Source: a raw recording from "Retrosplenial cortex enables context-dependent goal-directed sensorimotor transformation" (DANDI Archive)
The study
Thirsty head-fixed mice learn to lick for water within 1 s of a 3 ms whisker deflection, but only while one of two background noises plays (alternating every 20 trials). Licking after a 10 ms tone is always rewarded. The authors ask how context changes the flow of cortical activity from sensation to movement.

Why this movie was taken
It is one of many widefield recordings, not chosen for what it shows. Awake female mouse PB174; left dorsal cortex through the cleared skull; jRGECO1a (line inferred), brighter with more population calcium. One panel, dF/F, -1.5% (black) to +7.3% (white), each pixel's 25th percentile subtracted. No haemodynamic, motion or bleaching correction, so blood volume and movement can alter brightness. Anterior right, lateral up, midline along the bottom; top right corner outside the brain. Pixels 27.8 µm; single cells unresolved. 200 frames, 0.15 s each (15 raw frames averaged), 0-29.85 s. Brown noise (whisker rewarded). Whisker 2.9 s, lick ~3.3 s; tone 11.3 s, lick ~11.6 s; whisker 19.8 s, lick ~20.2 s; water each time. Other movements unlisted. Approximate atlas positions (x from left, y from top, %): whisker S1 (36,42), S2 (34,26); auditory (26,18); tongue/jaw S1 (61,41), M1 (74,52); anterolateral motor (80,66); whisker M1/M2 (70,81); retrosplenial (43,90).

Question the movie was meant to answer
Where and when, if at all, does cortical fluorescence change around whisker deflections, the tone and licking in this context?

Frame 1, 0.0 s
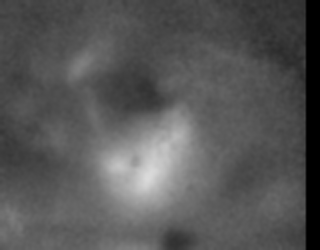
Neurons across the left dorsal cortex of an awake, thirsty mouse are being read out as populations, as jRGECO1a brightens when calcium enters spiking cells and their processes; the labelled cell types are not stated, and in Thy1-jRGECO1a lines, for example, they are mainly pyramidal (PMC6181368). A whisker deflection normally reaches whisker S1 within tens of milliseconds by way of brainstem and thalamus, then S2 and whisker motor cortex. Licking involves tongue/jaw sensory and motor areas and anterolateral motor cortex, while a tone reaches auditory cortex. The experiment asks how a noise that makes the whisker worth acting on shapes this route from sensation to movement.

No listed stimulus has come yet, but the cortex is not silent. A broad territory medial to whisker S1, roughly where limb and trunk S1 and adjoining parietal cortex should lie, is strongly active and reaches forward toward tongue/jaw S1. The mouse is probably shifting its posture or moving its limbs, although spontaneous activity could look the same and no behaviour is shown. Whisker S1 is comparatively dim and the frontal motor areas are near baseline, while a small strip near auditory cortex and S2 is mildly raised. Uncorrected blood volume may contribute, so one frame cannot establish the cause.

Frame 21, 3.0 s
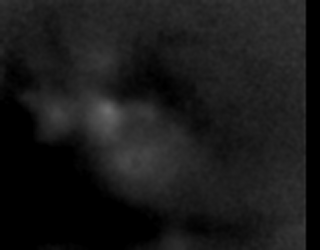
Whisker S1 now responds to the deflection at 2.9 s. Its compact patch gains about 1.5% over its surroundings within 0.15 s while almost all surrounding cortex falls, so this is local recruitment, probably thalamic input amplified by cortical circuits. S2 shows at most a faint local excess. A weaker patch posterior to whisker S1 could be spread into neighbouring association or visual cortex, or unrelated activity. The lick is still about 0.3 s away, and tongue/jaw and anterolateral motor cortex fall rather than rise. Trained mice can suppress orofacial cortex after a deflection (PMC8285666), but this fall started earlier.

Before the stimulus, activity left the limb/trunk territory, formed an arc lateral and anterior to whisker S1 by 1.1 s and broke into patches. It then returned as a broad surge at 2.3 s that took in limb/trunk S1, retrosplenial cortex and whisker S1 itself, where the responding site was brighter (about 4%) than after the deflection (about 2%). These alternating patterns probably reflect changing movements, though spontaneous activity remains possible.

That surge has been ebbing across the cortex since about 2.4 s. The broad fall at 3.0 s, deepest in posterior-medial cortex including retrosplenial, therefore mostly continues a decline the deflection did not start. Reduced synchronous firing, movement or blood volume could each contribute.

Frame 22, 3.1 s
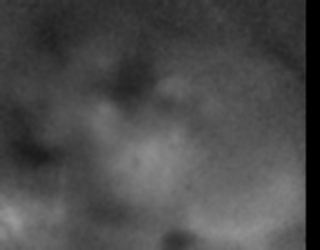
Activity now spreads from the whisker response into a broad sensorimotor network, just before or around the lick at about 3.3 s. Whisker S1 holds roughly its earlier level but stands out less, because limb/trunk S1 medial to it brightens and a band of medial frontal cortex, bordering or overlapping whisker M1/M2, rises from near baseline. Whisker S1 is known to project to whisker motor cortex, so this order fits sensory-to-motor flow, but preparatory body movement or arousal could recruit the same areas.

Anterolateral motor cortex and tongue/jaw M1 rise only as part of this wider increase, and a small patch brightens beside tongue/jaw S1, so no distinct licking focus can be claimed. S2 keeps a faint local excess over its surroundings, small beside the whisker S1 response.

Posterior-medial cortex, including retrosplenial, rebounds from below the display floor, most strongly at its posterior edge, probably in visual or retrosplenial territory. This reversal within 0.15 s makes slow blood-volume change a less likely sole cause of the earlier dip; neural activity or head/brain movement remains plausible.

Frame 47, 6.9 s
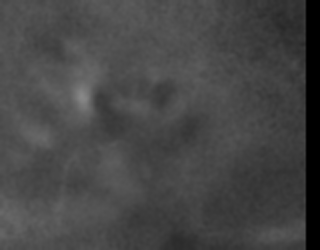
Licking and drinking now recruit the orofacial network. Tongue/jaw S1 forms a sharp focus by 3.3 s, at about the time of the lick, and holds it until about 4.2 s, while a broad band runs from it into tongue/jaw M1 and anterolateral motor cortex. The small patch seen at 3.1 s lies at this site, so it was probably its beginning. Tongue movement, water contact and motor commands could all contribute, and reward arousal may widen the response: limb/trunk S1, a medial frontal strip and the posterior-medial edge brighten too. Cortex around whisker S1 stays dark, so this is not simply a prolonged whisker response.

The orofacial band weakens from 4.3 s and is largely gone by 4.8 s. Limb/trunk S1 then surges beyond the display ceiling at 5.4 to 5.6 s, joined by a separate patch at the border of auditory cortex and S2 and a modest medial frontal rise. This suggests a separate limb or postural movement, though none is documented. In other work, running depolarises limb and auditory cortex but hyperpolarises barrel cortex (PMC5883328), which would fit this pairing beside a dark whisker core. The surge fades over about 0.8 s, too quickly for slow blood volume alone.

By 6.9 s most cortex is quiet and even, with only a small focus just posterior to whisker S1, possibly whisking or spontaneous activity.

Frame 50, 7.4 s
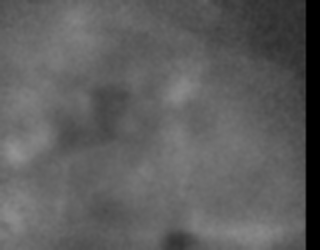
The cortex moves from local patches into a broad, unprompted activation, probably the start of a body or facial movement or a rise in arousal, since no listed stimulus falls here. First, the focus posterior to whisker S1 bends into an arc along its posterior-lateral margin at 7.0 s and weakens by 7.2 s, while a second patch strengthens at its anterior margin. Self-generated whisking could recruit neighbouring whisker columns in turn, though a spontaneous wave is equally possible. Meanwhile limb/trunk S1 dims.

By 7.4 s frontal, medial and lateral cortex have all risen within a single 0.15 s step, with a focus at tongue/jaw S1 that was faint at 7.2 s. An unlisted lick or jaw movement could explain that focus. The core of whisker S1 remains comparatively dark, so this differs from the deflection response. The rise is too abrupt for slow blood volume alone, and the region outside the brain changes little, arguing against a uniform light change; head or brain movement could still contribute.

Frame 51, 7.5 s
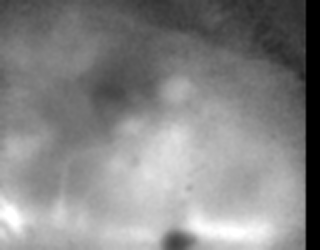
The activation that began at 7.4 s now concentrates in limb/trunk S1, retrosplenial cortex and medial frontal cortex, making a vigorous limb or whole-body movement with arousal the likeliest cause. Limb/trunk S1 and retrosplenial cortex each brighten by more than 3% within 0.15 s, and frontal motor cortex, including whisker M1/M2, rises broadly with them. A strip along the frontal midline and a spot at the posterior-medial edge reach the display ceiling. Tongue/jaw S1 keeps its focus but gains less than limb cortex, so licking alone would not explain this pattern, although the map resembles the one during licking at 3.3 to 4.2 s and an unlisted lick could be part of it. Auditory cortex and S2 change little, and the lateral core of whisker S1 stays dark, unlike after the deflection.

Simultaneous motor commands, limb feedback and neuromodulatory drive could produce such rapid recruitment, although a spontaneous cortical event remains possible. Brain movement probably adds to the signal, because vessel-like lines, small spots and the cortical border sharpen at the same moment. The brightest midline and posterior edges are the least secure evidence of spiking, as mice with calcium-insensitive tdTomato also show task-related midline and frontal signals (PMC8285666).

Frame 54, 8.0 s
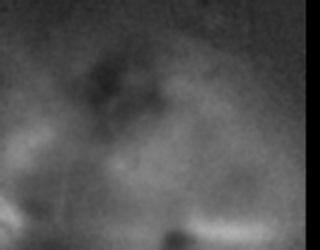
The movement-like activation is now subsiding, so its drive was brief. Limb/trunk S1 and medial frontal cortex ease slightly at 7.7 s, drop sharply by 7.8 s and are only modestly raised at 8.0 s. Since jRGECO1a signals take a few hundred milliseconds to decay, much of the firing had probably slowed before the fluorescence did.

The decline is not uniform. A posterior patch, probably visual cortex, brightens further at 7.7 s while limb cortex is already dimming, then fades. In other work, arousal and movement modulate mouse visual cortex, so this could be a delayed effect of the same event, though visual input or a spontaneous wave is possible.

Whisker S1 darkens further, and the dark zone spreads over its medial and anterior parts. Reduced whisker input or local inhibition could explain this; early blood-volume change may add. The bright midline and posterior edges fade with the sharp vessel-like features, supporting a brain-movement contribution at 7.5 s.

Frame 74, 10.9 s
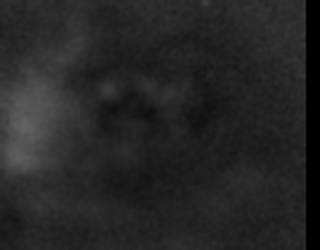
With no listed stimulus, the cortex alternates between two opposed patterns before going quiet. Limb/trunk S1 first brightens again, peaking at 8.1 to 8.3 s while frontal cortex fades, probably a second, smaller limb movement, and falls to baseline by 9.0 s. At 9.4 s tongue/jaw S1, cortex just medial to it and a region posterior to whisker S1, probably visual or association cortex, brighten while medial parietal and retrosplenial cortex darken. A small jaw, tongue or forelimb movement could explain the anterior focus.

By 10.5 s the pattern has largely reversed: limb/trunk cortex rises, with foci near whisker S1 and at the anterior edge of limb/trunk cortex, probably in forelimb S1, and a patch near auditory cortex. Tongue/jaw S1 itself is near baseline, so combined limb and whisker movement is more plausible than licking, as is a spontaneous event. The auditory-area rise precedes the 11.3 s tone, so it cannot be tone-evoked.

This pattern collapses by 10.9 s, leaving mainly a posterior, probably visual, patch. Sensorimotor and frontal cortex therefore approach the tone from a low, fairly even state.

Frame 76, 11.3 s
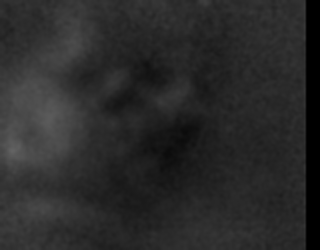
Visual cortex and medial cortex keep shifting on their own as the tone arrives. The posterior, probably visual, patch spreads toward whisker S1 by 11.1 s, then dims in its centre by 11.3 s while its anterior side stays active, as an outward-travelling spontaneous wave would. No visual stimulus is listed, though movement or arousal could contribute.

At 11.1 s a dark band crosses limb/trunk S1 and retrosplenial cortex. Retrosplenial cortex has largely recovered by 11.3 s, but part of limb/trunk S1 remains dark. The state before the tone was therefore less even than I said. Because this dip precedes the tone, it weakens stimulus-recruited inhibition as the explanation for the similar dip at 3.0 s; fluctuating synchrony or brain movement fits both.

A streak near auditory cortex, already present at 10.9 s, broadens slightly. The current 0.15 s average may include the tone's first moments, so a small early response is possible but not separable. Frontal motor cortex remains quiet before the lick at about 11.6 s.

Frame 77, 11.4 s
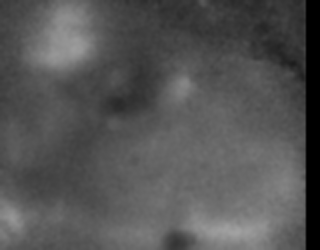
The tone now drives auditory cortex, and much of sensorimotor and frontal cortex joins within the same 0.15 s step, shortly before the lick at about 11.6 s. The faint streak near auditory cortex becomes a strong, compact patch, most likely thalamic input amplified locally, although the activity already there may add to it. The core of whisker S1 stays dark, so the initial sensory focus differs from that at 3.0 s.

Frontal motor cortex, including whisker M1/M2 and anterolateral motor cortex, rises from a quiet state, most along its medial edge, and limb/trunk S1 reverses its dip. A focus also strengthens beside tongue/jaw S1, where a faint patch already lay. Lick preparation, early jaw or body movement and tone-evoked arousal could all contribute. As at 3.1 s, frontal recruitment is broad before the lick, suggesting a shared component after either cue. At this sampling, the order from auditory to frontal cortex is unresolved.

The earlier visual activity keeps its level but no longer stands out against this wider rise. The bright midline and posterior edges may partly reflect brain movement.

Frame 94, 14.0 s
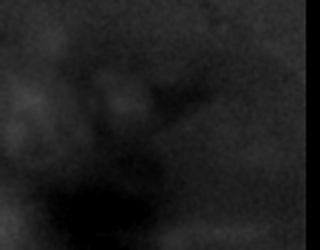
The tone response hands over to a licking and movement network, which then shuts down. By 11.8 s auditory cortex has lost most of its patch, leaving a small focus toward S2, as expected for a brief sound. Meanwhile tongue/jaw S1, strongly raised from about the lick at 11.6 s, peaks, a band runs from it into tongue/jaw M1 and anterolateral motor cortex, and limb/trunk S1 brightens strongly. The similar orofacial pattern after the whisker-triggered lick ties it to licking and drinking rather than the cue; body movement and reward arousal probably widen it.

The network weakens by 12.3 s but holds to 12.6 s, perhaps sustained by repeated licks, then fades by 13.1 s. The bright midline and posterior edges fade with it, consistent with movement ending.

By 14.0 s frontal cortex is quiet and the tongue/jaw S1 region is darker than its surroundings. Retrosplenial and medial parietal cortex, mildly raised at 13.5 s, fall below the display floor without a listed stimulus. Reduced synchronous firing is plausible; blood volume may add, but this drop is fast for it alone.

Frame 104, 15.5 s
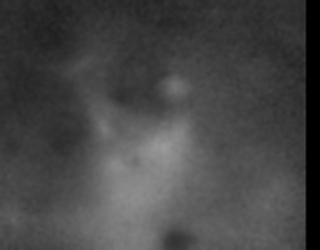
Whisker cortex and posterior, probably visual, cortex become active together without a listed stimulus, then yield to limb/trunk S1. From 14.3 to 15.0 s activity occupies the lateral and anterior parts of whisker S1 and its margin, changing shape between frames, while the posterior patch brightens with it. Self-generated whisking with mild arousal is plausible, as is a spontaneous event. Unlike the compact deflection response, this activity lasts about 0.7 s.

By 15.2 s whisker S1 has faded, and retrosplenial cortex, which recovered from its dip by 14.3 s, holds a patch that had formed by 15.0 s. That patch spreads along the midline at 15.3 s, and one 0.15 s step later limb/trunk S1 surges, merging medially with parietal and retrosplenial cortex. The core of whisker S1 stays dark, although its posterior margin joins the limb activity, and posterior cortex dims. Frontal cortex rises only modestly. A limb or postural movement is the likeliest cause, with a small focus at the site active during licking suggesting some facial involvement.

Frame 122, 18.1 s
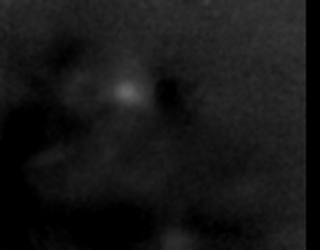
With no listed stimulus, the mouse's cortex keeps switching between limb, facial and whisker territories. Limb/trunk S1 loses most of its activity by 15.9 s, then surges weakly twice. At 16.5 to 16.7 s it rises with frontal cortex, and a focus forms at the tongue/jaw site active during licking and persists to 16.8 s, so this map resembles the licking one and an unlisted lick or jaw movement is plausible. At 17.7 s it rises again, after the medial-anterior margin of whisker S1 has been active at 17.2 to 17.4 s. A mixed bout of limb, facial and whisker movement would explain this, as would spontaneous activity.

By 18.1 s limb/trunk S1 has collapsed and a compact focus occupies or borders whisker S1, 1.7 s before the next deflection. It is probably self-generated whisking or spontaneous, and it lies anterior-lateral to the site driven at 3.0 s, so position separates the two better than compactness does.

Posterior, probably visual, cortex falls below the display floor at 16.4 s, largely recovers by 16.8 to 17.0 s, then falls again and stays low until 18.1 s, when much of posterior and medial cortex is also at the floor. Loss of synchronous firing is plausible, but movement and blood volume could deepen a dip this broad and long.

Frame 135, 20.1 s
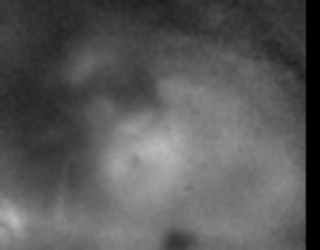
Whisker S1 responds to the 19.8 s deflection, and activity then reaches S2 and frontal cortex before the lick at about 20.2 s. The 18.1 s focus faded by 18.8 s, and diffuse activity then returned to whisker S1 with posterior cortex. The coming response site had begun to brighten just before 19.8 s, so part of its rise may have been under way. In the 19.8 s step a compact focus strengthens at almost the same site as at 3.0 s, posterior-medial to the 18.1 s one, as expected if the same whisker input arrived. By 20.0 s it peaks, a smaller separate focus stands out in S2, and frontal motor cortex, including whisker M1/M2, begins to rise. Posterior cortex falls too, but this starts before the deflection, as the fall at 3.0 s did, so stimulus-recruited inhibition is not needed to explain it.

By 20.1 s the evoked site is still raised but no longer stands out. Limb/trunk S1 dominates, frontal motor cortex rises broadly, and a patch appears between auditory cortex and S2. Sensory-to-motor spread, lick preparation, body movement and arousal could combine here. Tongue/jaw S1 joins without a distinct focus. The bright posterior-medial edge suggests added brain movement or blood signal.

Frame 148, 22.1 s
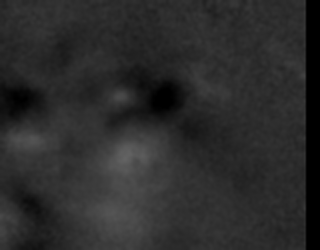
Licking now recruits the orofacial network, and the mouse then probably makes a vigorous limb or body movement. From about 20.3 s, within one 0.15 s step of the lick, tongue/jaw S1 forms a sharp focus that persists at 20.4 s, and a band runs into tongue/jaw M1 and anterolateral motor cortex. This third appearance, after either cue, strengthens its link to licking and drinking.

At 20.7 s that focus weakens while a small one emerges posteriorly in limb/trunk S1. By 21.0 s limb/trunk S1 exceeds the display ceiling, while the core of whisker S1 stays dark. Limb or postural feedback is the likeliest drive, although the movement is not documented. The patch near auditory cortex also strengthens and broadens without a listed tone, as it did in the 5.4 s limb surge. Running-related depolarisation of auditory cortex (PMC5883328), self-generated sound or neighbouring somatosensory input could explain it, so activity there is not specific to the tone.

Limb/trunk S1 declines through 21.8 s, with posterior whisker S1 briefly joining at 21.5 s, then nearly all cortex falls by 22.1 s. Cortex at the anterior margin of whisker S1 and a posterior patch drop to the display floor; synchronous firing probably falls there, perhaps with inhibition.

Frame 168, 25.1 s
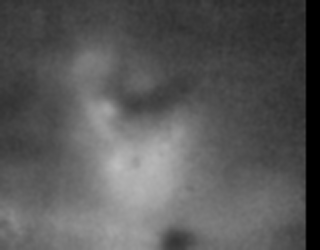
Without a listed stimulus, the cortex again passes activity between posterior, facial and limb territories. Posterior, probably visual, cortex builds strongly by 23.1 s and persists at 23.6 s, joined by retrosplenial cortex. This could reflect arousal, visual input or a spontaneous wave. By 24.0 s that activity weakens while an arc forms from the anterior-lateral margin of whisker S1 into tongue/jaw S1, as whisking combined with jaw movement might produce.

Nearly everything falls by 24.6 s, posterior cortex most deeply. Limb/trunk S1 then surges by 25.1 s, with frontal cortex modestly raised. A limb or postural movement is likeliest. The surge extends along posterior whisker S1 to a patch between auditory cortex and S2, repeating the limb-with-auditory-area pairing of 5.4 and 21.0 s without a tone. The posterior whisker strip includes the site driven by the deflections and is at least as bright here, so that site also takes part in movement-like events. Cortex anterior to whisker S1 stays dark.

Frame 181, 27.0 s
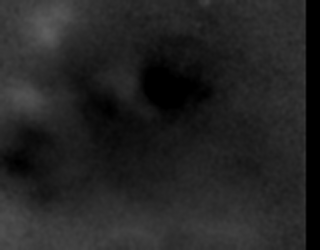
With no listed stimulus, the mouse probably makes two closely spaced bouts of limb, body and facial movement, possibly with unlisted licks, before cortical activity collapses. Limb/trunk S1 stays strongly active at 25.4 s while frontal motor cortex and tongue/jaw S1 rise broadly. By 25.6 s limb/trunk S1 and tongue/jaw S1 have dimmed more than frontal cortex, perhaps because motor or arousal drive outlasts feedback. At 25.8 s a sharp focus then forms at the tongue/jaw site used in licking, with the band into tongue/jaw M1 and anterolateral motor cortex, and persists at 26.0 s. This map closely matches those during the listed licks, so an unlisted lick is the likeliest explanation. Limb/trunk S1 rebounds only afterwards, at 26.1 s, with a smaller focus near auditory cortex and S2; whisker S1 stays mostly dark.

Activity fades by 26.4 s. It is low but even at 26.9 s, then most cortex falls in one 0.15 s step by 27.0 s, and the orofacial site and a posterior, probably visual, site reach the display floor. Suppression following activity is plausible at the orofacial site; blood volume or movement may add, but the final drop is too fast for blood volume alone.

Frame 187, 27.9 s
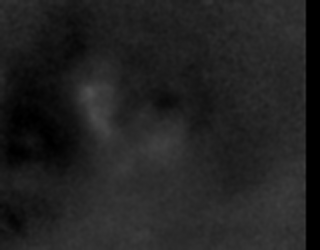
Whisker cortex becomes active without a listed stimulus, most likely through self-generated whisking, though a spontaneous event would look similar. The suppressed orofacial zone first grows forward across tongue/jaw S1 at 27.2 s, then contracts. By 27.3 s two foci rise in whisker S1 and at its anterior margin, and by 27.4 s they merge into one patch, joined by a small focus just medial to tongue/jaw S1, perhaps in forelimb or facial cortex. Limb/trunk S1 stays dim, so a large body movement is less likely.

By 27.8 s this activity has faded, limb/trunk S1 rises weakly, and a medial strip from retrosplenial to frontal cortex brightens. That strip is largely gone 0.15 s later, faster than jRGECO1a usually decays, so brain movement or blood probably contributes.

At 27.9 s weak activity remains along posterior whisker S1 while posterior, probably visual, cortex falls again.

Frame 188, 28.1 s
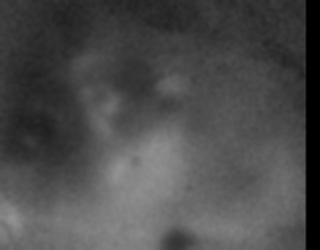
The mouse probably starts a limb or body movement, with some facial involvement, although no stimulus or behaviour is listed here. Limb/trunk S1 jumps from near-quiet to strongly active within 0.15 s, and activity extends medially into parietal and retrosplenial cortex. Frontal motor cortex rises broadly but less. Limb feedback, motor commands and arousal could act together, as in the similar event at 7.4–7.5 s; a spontaneous cortical event remains possible.

A compact focus appears at the tongue/jaw site that was active during licking, so jaw movement or an unlisted lick is possible. Posterior whisker S1 keeps its earlier activity and gains about as much as its surroundings, while cortex at its anterior margin and posterior, probably visual, cortex stay comparatively dark, so recruitment is selective.

The medial strip, gone at 27.9 s, returns as small vessel-like spots and the cortical border sharpen, so brain movement probably inflates the midline and posterior-medial signal.

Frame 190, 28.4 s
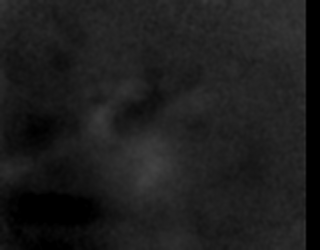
The movement-like activation ends almost at once, so its drive was brief. Frontal motor cortex and the medial strip lose most of their rise by 28.2 s, faster than jRGECO1a usually decays, so brain movement or blood volume probably inflated the broad rise at 28.1 s. Limb/trunk S1 and posterior whisker S1 fade more slowly and still hold weak activity at 28.4 s, making local firing more credible there.

The orofacial focus disappears in one 0.15 s step, and a dark patch deepens between whisker S1 and tongue/jaw S1, reaching the focus's margin. Local inhibition after brief facial input is plausible, as in the suppression at 27.0 s, but the frames cannot show inhibition directly.

Posterior-medial cortex, probably retrosplenial and adjoining visual areas, stays mid-level at 28.2 s, then falls below the display floor by 28.4 s with no listed stimulus. Lost synchronous firing probably contributes, although movement or blood volume may deepen the dip. This again shows that such dips need no deflection.

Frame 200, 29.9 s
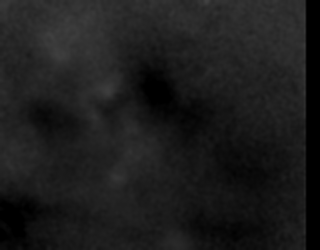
Whisker cortex activates once more without a listed stimulus, then activity passes to posterior and lateral cortex. By 28.7 s a compact focus occupies anterior whisker S1, where cortex was dark at 28.4 s, so any inhibition there was brief. Self-generated whisking is plausible, as is spontaneous activity. The focus fades and shifts slightly forward by 29.1 s. Meanwhile posterior, probably visual, cortex strengthens at 28.8 s, then a patch peaks just behind auditory cortex without a tone. Limb/trunk S1 and medial parietal cortex darken as whisker cortex is active, so a large limb movement is unlikely.

By 29.4 s activity is weak and even, with only a small posterior whisker S1 focus at 29.6 s. At 29.9 s cortex between whisker and tongue/jaw S1 reaches the display floor, probably from reduced synchronous firing, perhaps with inhibition.

Across the movie, whisker and tone cues preceded broad sensorimotor activation, then a similar orofacial pattern during licking. Comparable unprompted activity means three trials cannot isolate cue-driven flow or test context.

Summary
Cortical sensory areas normally receive thalamic input and share it with motor areas, while movement and arousal feed activity back across the dorsal cortex. In this mouse, both deflections brightened almost the same site in whisker S1 (3.0 s and 19.8–20.0 s), with a smaller S2 focus, and the tone brightened auditory cortex (11.4 s). Before each lick, limb/trunk S1 and frontal cortex, including whisker motor cortex, joined broadly (3.1, 11.4, 20.0–20.1 s). At about the time of each lick, tongue/jaw S1 formed a focus, with a band into tongue/jaw M1 and anterolateral motor cortex (from 3.3, 11.6 and 20.3 s), whichever cue came first.

Between trials the cortex was seldom still. Limb/trunk S1 surged without listed stimuli (0.0, 2.3, 5.4, 7.5, 15.5, 21.0, 25.1, 28.1 s), probably through limb or postural movement. The licking map recurred without a listed lick (16.7 s; most clearly 25.4–26.0 s), probably through unlisted licks. Whisker S1 activated spontaneously or through whisking (18.1, 27.4, 28.7 s), and quiet spells followed (14.0, 29.9 s). Uncorrected brain movement and blood volume probably inflated some midline and posterior-medial changes, notably at 7.5 s.

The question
Partly. After deflection, fluorescence rises first in whisker S1 (3.0, 19.8 s), then one 0.15 s step later in frontal motor cortex (3.1, 20.0 s), and then in a tongue/jaw focus at about the lick (3.3, 20.3 s). S2 shows a small focus, faint at 3.0 s and clearer at 20.0 s. The tone raises auditory cortex together with frontal and limb cortex in one step (11.4 s). Sampling at 0.15 s cannot order areas within a step, and no frontal focus separates lick preparation from body movement or arousal. Similar unprompted events (2.3, 7.4–7.5, 25.4–26.0, 28.1 s) weaken attribution, and the second whisker response began from a site already brightening. With three trials in one context, the movie cannot show any context effect.

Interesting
1. Limb/trunk S1 often surges while the core of whisker S1 stays dark (0.0, 5.4, 7.5, 21.0, 25.1 s), though not at 2.3 s. Running depolarises limb cortex and hyperpolarises barrel cortex in other mice (PMC5883328), so an arousal or movement effect is plausible, as is simply no whisker input. The pattern is moderately secure, its cause uncertain. Face and limb video with interneuron imaging would test it.

2. A patch near auditory cortex and S2 brightens with limb/trunk S1 without a tone (5.4, 21.0, 25.1 s; weakly at 0.0 s), close to the patch the tone drives. It could be the body map in S2, running-like depolarisation of auditory cortex (PMC5883328), or hearing self-made sound. Much of the pairing follows the cortex-wide level, so confidence is low to moderate. Mapping both areas by limb touch and tones, with a microphone running, would separate them.

3. Retrosplenial and adjoining posterior-medial cortex dips below the display floor around a deflection (3.0 s) and without one (14.0, 28.4 s). The 3.0 s fall began about half a second before the deflection, so it is not a stimulus response. Internal state shifts may desynchronise or silence this cortex, but a calcium-insensitive tdTomato mouse in this dataset shows posterior-medial swings of up to about 4% in half a second, so neural origin is uncertain. Haemodynamic correction, electrophysiology and pupil tracking would test this.

